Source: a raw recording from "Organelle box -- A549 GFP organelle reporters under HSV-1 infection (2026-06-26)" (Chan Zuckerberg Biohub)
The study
Live A549 human lung adenocarcinoma cells, each well carrying one GFP-tagged organelle marker, were left uninfected or given mCherry-tagged herpes simplex virus 1 (HSV-1) at MOI 3 and imaged on a spinning-disk confocal.

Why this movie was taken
It is one of 32 infected fields (wells B3, C3) filmed with this marker, beside 9 uninfected fields (well A3), as part of a collection covering several organelle markers. Nobody chose it for what it shows. Top left: GFP-tagged SLC3A2, a plasma membrane marker (maximum projection, which may not span the whole cell depth). Top right: label-free phase, one plane. Bottom left: the virus's mCherry, which fills infected cells, one plane. Bottom right: Hoechst (DNA), one plane. Seven frames, at 0, 3, 6, 9, 12, 15 and 18 h after virus was added; 0.352 µm per pixel. Fluorescence is shown with gamma 0.7 and fixed contrast, and the brightest parts can saturate. Bleaching, drift and focus are not corrected. Cells can move, divide or detach unseen between frames; fields of one well may overlap.

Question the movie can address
Do the plasma membrane marker, cell shape, nuclei and viral mCherry signal change over 18 h after virus is added, and if so when and in which cells?

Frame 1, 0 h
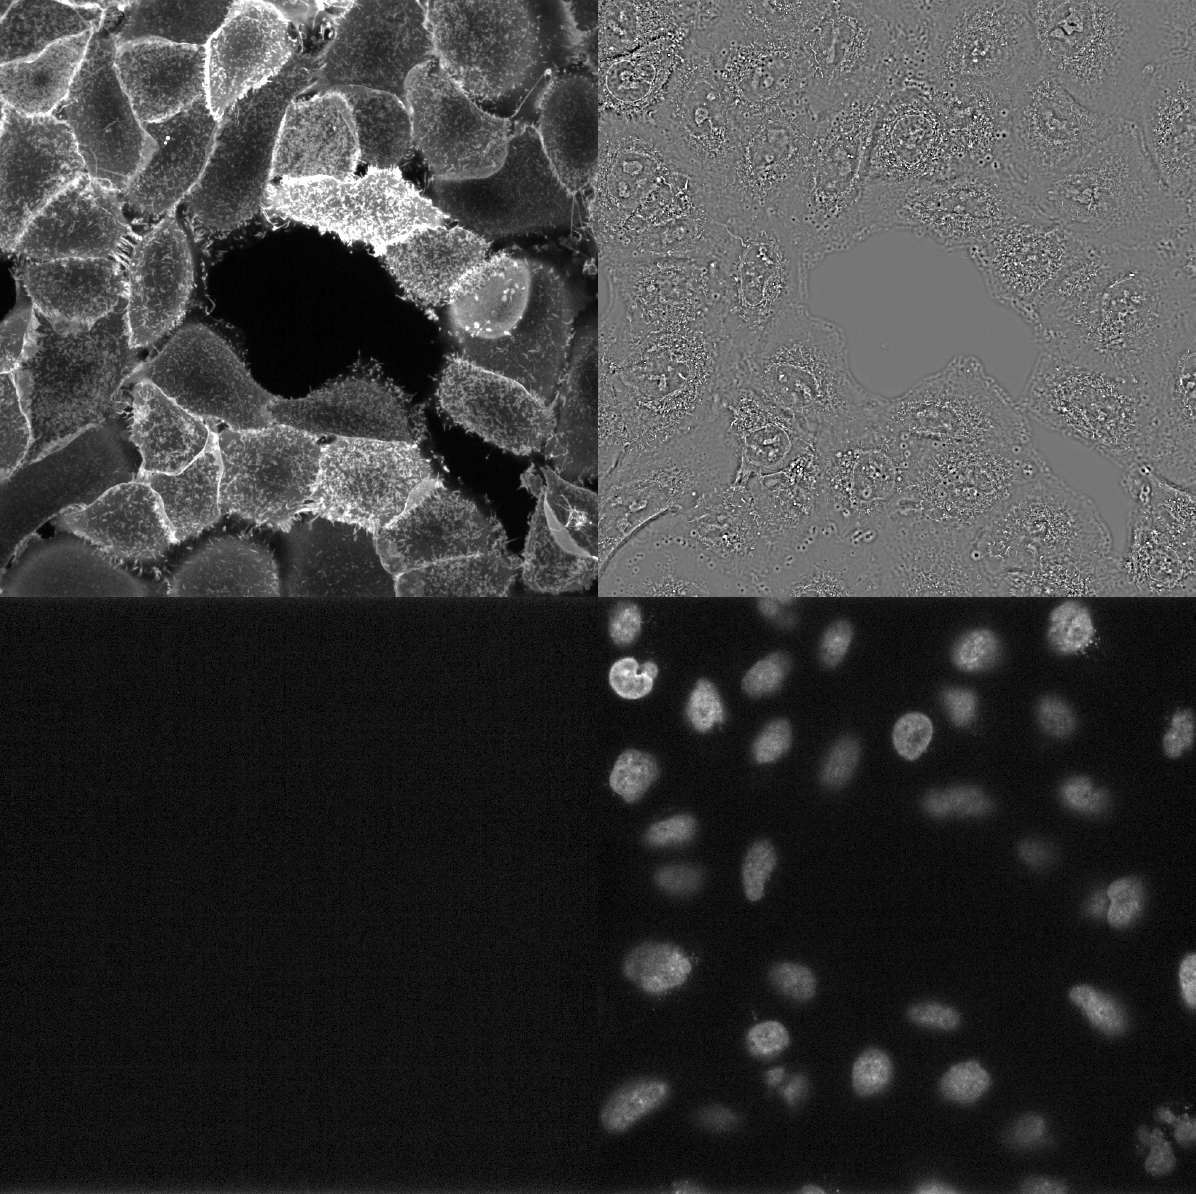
These A549 cells, a human lung adenocarcinoma line, form a nearly continuous epithelial sheet around a cell-free gap. They carry GFP-tagged SLC3A2 (CD98 heavy chain), which partners with light chains such as LAT1 to bring amino acids across the plasma membrane and, in other work, also binds β1 integrins. The marker therefore traces the cell surface and the supply of a nutrient transporter.

HSV-1 normally fuses with a host membrane, delivers its genome to the nucleus and expresses genes in waves there. It then replicates its DNA and assembles capsids, while host expression, chromatin and cytoskeleton are remodelled. The experiment asks when that programme reaches the surface, cell shape and nuclei, with mCherry reporting viral gene expression.

At 0 h the cells look uninfected. No mCherry rises above background, as expected before the virus has made protein. SLC3A2 coats short, microvillus-like protrusions over the cells and concentrates along many cell–cell contacts; its level differs widely between neighbours, so each cell is its own baseline. Cells are spread and flat, with fine protrusions at free edges. One rounder cell beside the gap carries bright SLC3A2 clumps, and a few nuclei are lobed or fragmented; with virus only just added, these abnormalities probably predate infection.

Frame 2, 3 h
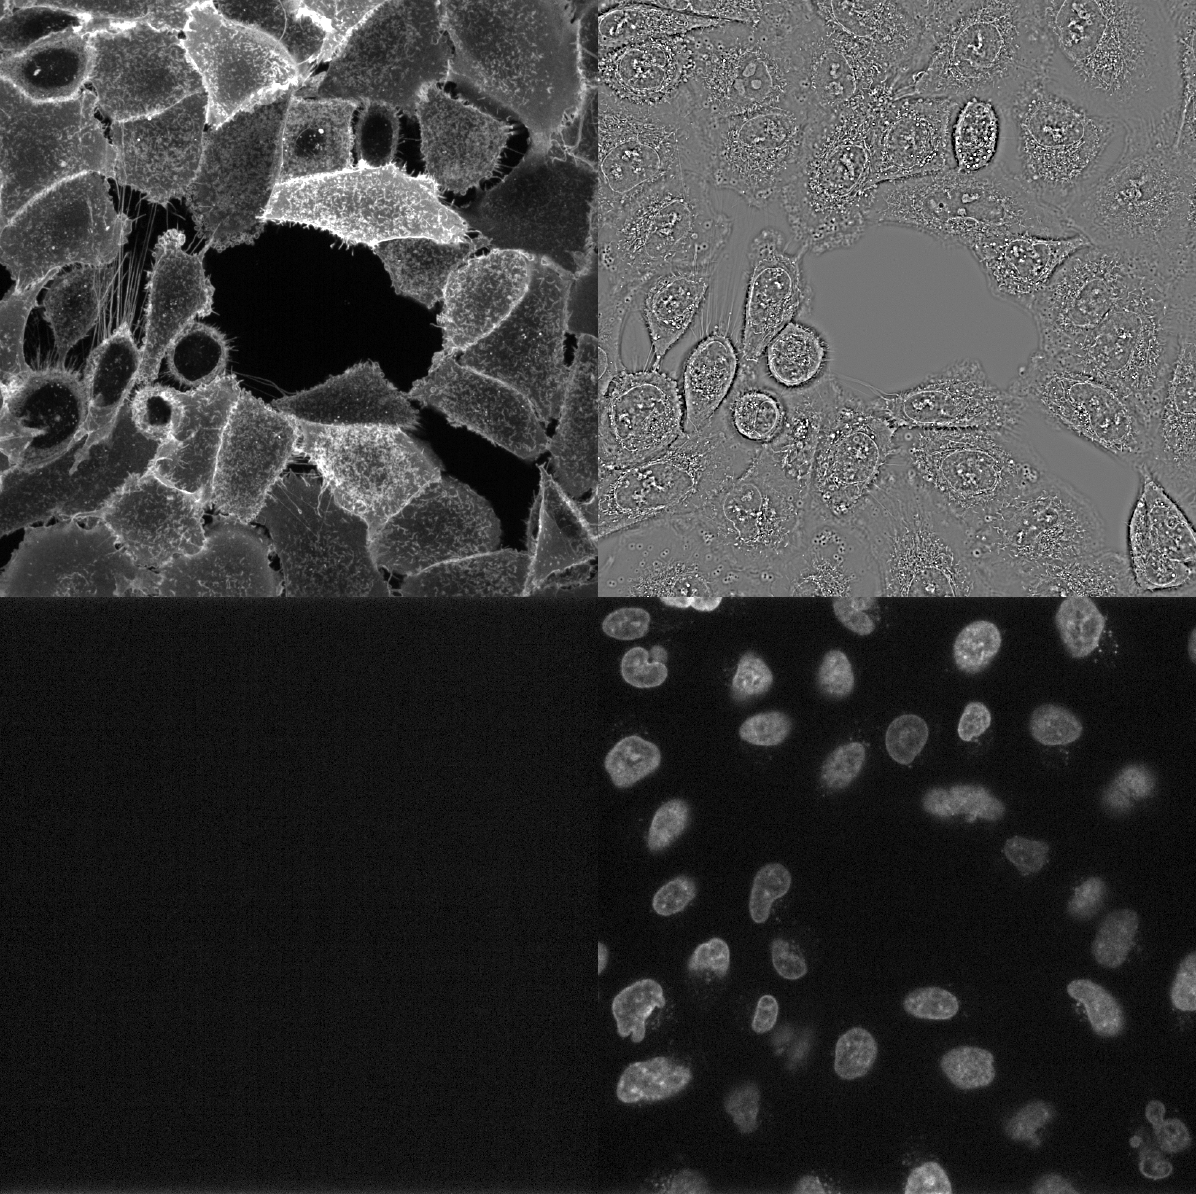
A subset of cells has pulled in from its neighbours, loosening the sheet before viral mCherry rises detectably. Left of the gap, several once-spread cells are now narrow or round. They stay tethered by long SLC3A2-coated threads, probably retraction fibres left where adhesions held as the cell body contracted. Chains of small SLC3A2-ringed blebs line some free edges, which also fits contraction pushing membrane off the cortex. The dark, rimmed centres probably mean these cells have grown taller than the projected depth, not that they have lost SLC3A2.

Their nuclei are compact but intact, without condensed chromosomes, which argues against mitotic rounding. Early viral proteins or entry signalling could be driving actomyosin contraction and adhesion loss, since reporter fluorescence can lag infection. Two uninfected fields from the control well instead spread further into open space over these three hours, so the response goes with exposure to virus, although they cannot rule out stress from the inoculum itself.

Most other cells remain spread with microvilli and marked contacts, so the response is uneven. The rounder cell beside the gap appears to have lost its SLC3A2 clumps. Nuclear outlines are sharper, but focus may explain that.

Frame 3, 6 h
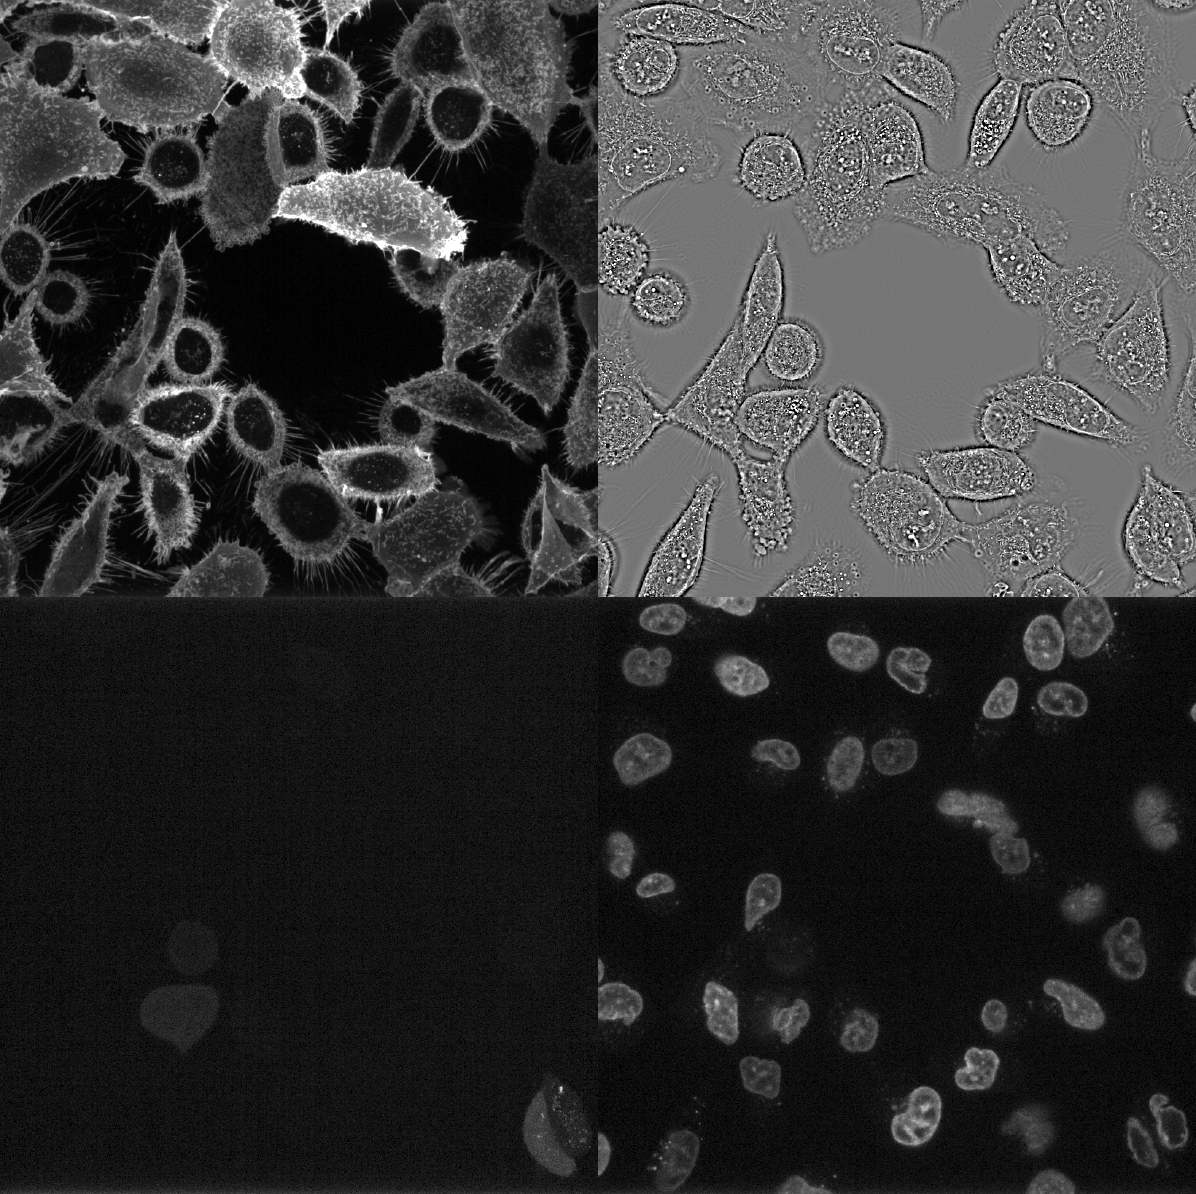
Contraction has spread through much of the population, and the sheet is breaking into separate cells. Most cells around the gap have rounded or narrowed, and radial SLC3A2-coated threads mark where their edges withdrew. SLC3A2-covered area has fallen from about 90% to 65% of the field, whereas in two uninfected fields it has grown, so viral remodelling of actin and adhesions fits better than a general culture effect. The response remains uneven: the SLC3A2-bright cell above the gap is still spread.

Viral mCherry is now detectable, though mostly weak, in the round cell beside the gap, the cell just below it and a contracted pair at the lower right. One cell of that pair already holds mCherry puncta. Many equally rounded cells lack mCherry, so shape change often precedes detectable reporter; whether those cells are infected is unresolved.

SLC3A2 still marks the surface and its protrusions, but its average projected signal over covered areas is about 30% below 0 h, and the upper-left cell dims while still flat. Some marker may therefore be leaving the surface, although taller cells also escape the projection. Puncta within the dark centres may be endocytic vesicles. Several nuclei look more folded or rimmed, perhaps because cell tension fell or viral replication is displacing chromatin; the single plane cannot separate these.

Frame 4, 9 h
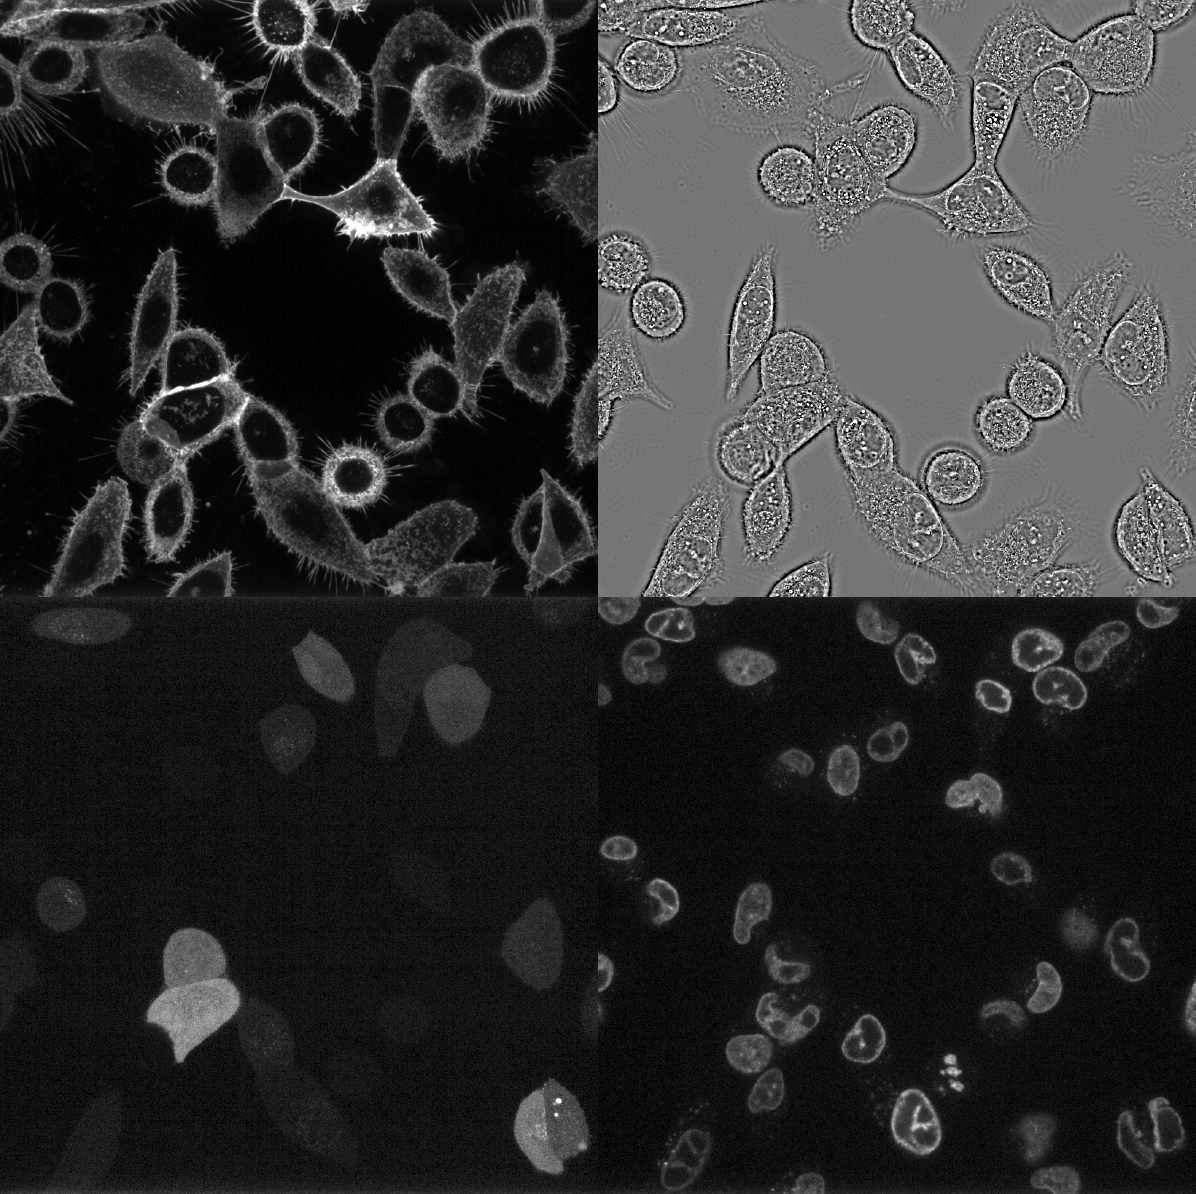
Viral gene expression has now reached many cells. mCherry is strongest in the pair left of the gap and the lower-right pair that showed it first, and weaker in many others, so cells seem to run the programme from different start times. Several cells that were rounded but dark at 6 h now carry mCherry, supporting the idea that shape change preceded detectable reporter; other rounded cells remain near background.

Many nuclei now show Hoechst as a rim with internal strands around dark spaces, which the uninfected fields do not develop. This fits viral replication compartments pushing host chromatin aside, as described for HSV-1 elsewhere (PMC6832731), though no viral DNA or protein marks them directly.

The SLC3A2-bright cell above the gap has finally contracted, leaving a thick tether to its neighbour. The brightest mCherry pair press together along an SLC3A2-rich boundary, so they have not visibly fused; stacked membranes could explain its brightness. One rounded SLC3A2-bright cell below the gap contains tight, separate DNA clumps inside an intact, protrusion-covered surface. It is most likely in mitosis, perhaps with irregularly grouped chromosomes, rather than dying. Its mCherry is barely above background, so rounding here probably belongs to division, not to the viral response.

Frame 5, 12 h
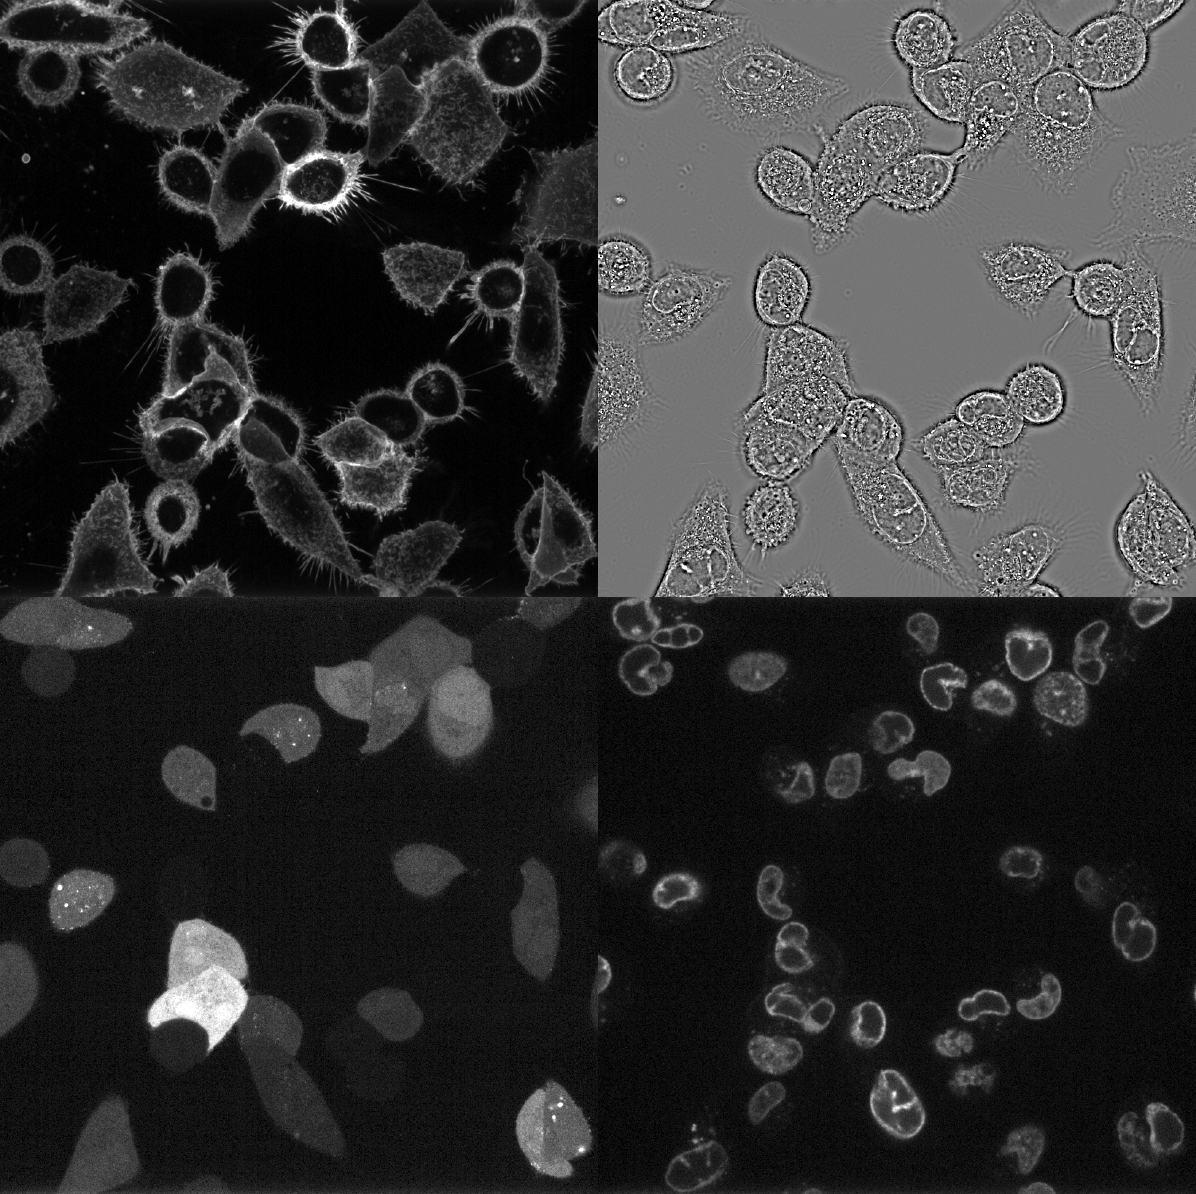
Viral gene expression has climbed steeply and widened: mCherry rises further in the pair left of the gap, across the upper cluster and in cells barely positive at 9 h. The reporter is also becoming unevenly placed. In the upper cell of the bright pair it is roughly a third stronger inside the chromatin-rimmed nuclear lobes than in the cytoplasm, and in several other cells most bright puncta lie within the nuclear outline. Viral nuclear assemblies could hold this mCherry, though some puncta sit outside nuclei and may be something else.

Contraction is partly reversing. Positive cells at the far left and right of the gap have flattened again, while several of the roundest cells, including the now fully rounded SLC3A2-bright cell, remain near background. Rounding therefore does not simply predict reporter expression; these cells may be late in the programme, resisting infection, or responding to stress.

The cell with condensed DNA below the gap has divided into two adjoining small cells with mottled nuclei. Both carry mCherry only just above background, consistent with infection that is absent or not advanced there. In other work, most infected cells that divided showed no further viral expression afterwards (PMC5676043).

SLC3A2 still outlines every cell, and sharp mCherry borders against dark neighbours argue against fusion. Rimmed nuclei persist.

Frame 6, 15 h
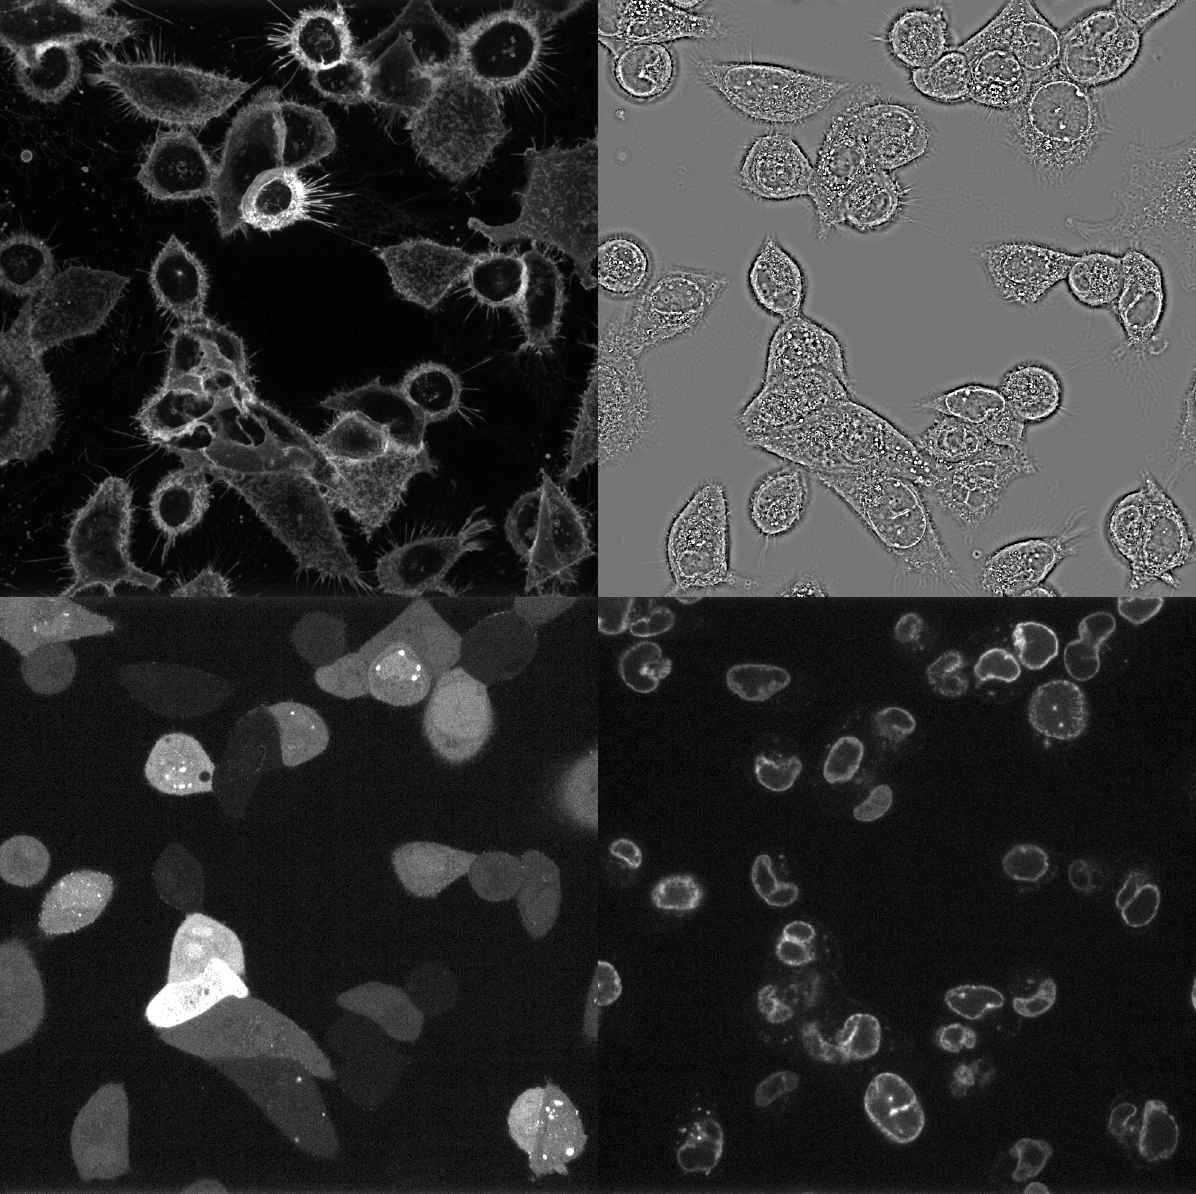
The programme is now reaching late cells. Weak mCherry appears in round cells in the upper cluster, above the bright pair and right of the gap, so several rounded cells that were dark at 12 h were late, not uninfected. The most SLC3A2-bright round cell is still near background.

The flat cell at the upper left shows the sequence particularly well: it has narrowed to a spiky spindle, its chromatin has shifted to a rim, and faint mCherry has appeared, all within three hours. That supports a common response on different clocks.

In early cells, mCherry puncta enlarge, especially in two upper cells. In the upper cell of the bright pair, mCherry stays concentrated within both chromatin-rimmed nuclear lobes, perhaps because the reporter occupies space that chromatin has vacated. Its partner is largely saturated.

Two infected neighbours below this pair have probably fused. At 12 h they were a dim round cell and a brighter one, about 270 and 300 µm² in the mCherry plane, each with its own nucleus. Now one even mCherry territory of about 930 µm² holds two adjacent nuclei, while an SLC3A2 mesh with large holes lies over it and the pair, perhaps remnants of merging or overlapping membranes. HSV-1 glycoproteins can drive such fusion, but the merger fell between frames and one cell sliding over the other remains possible. Other mCherry borders stay sharp, and no lysis is evident.

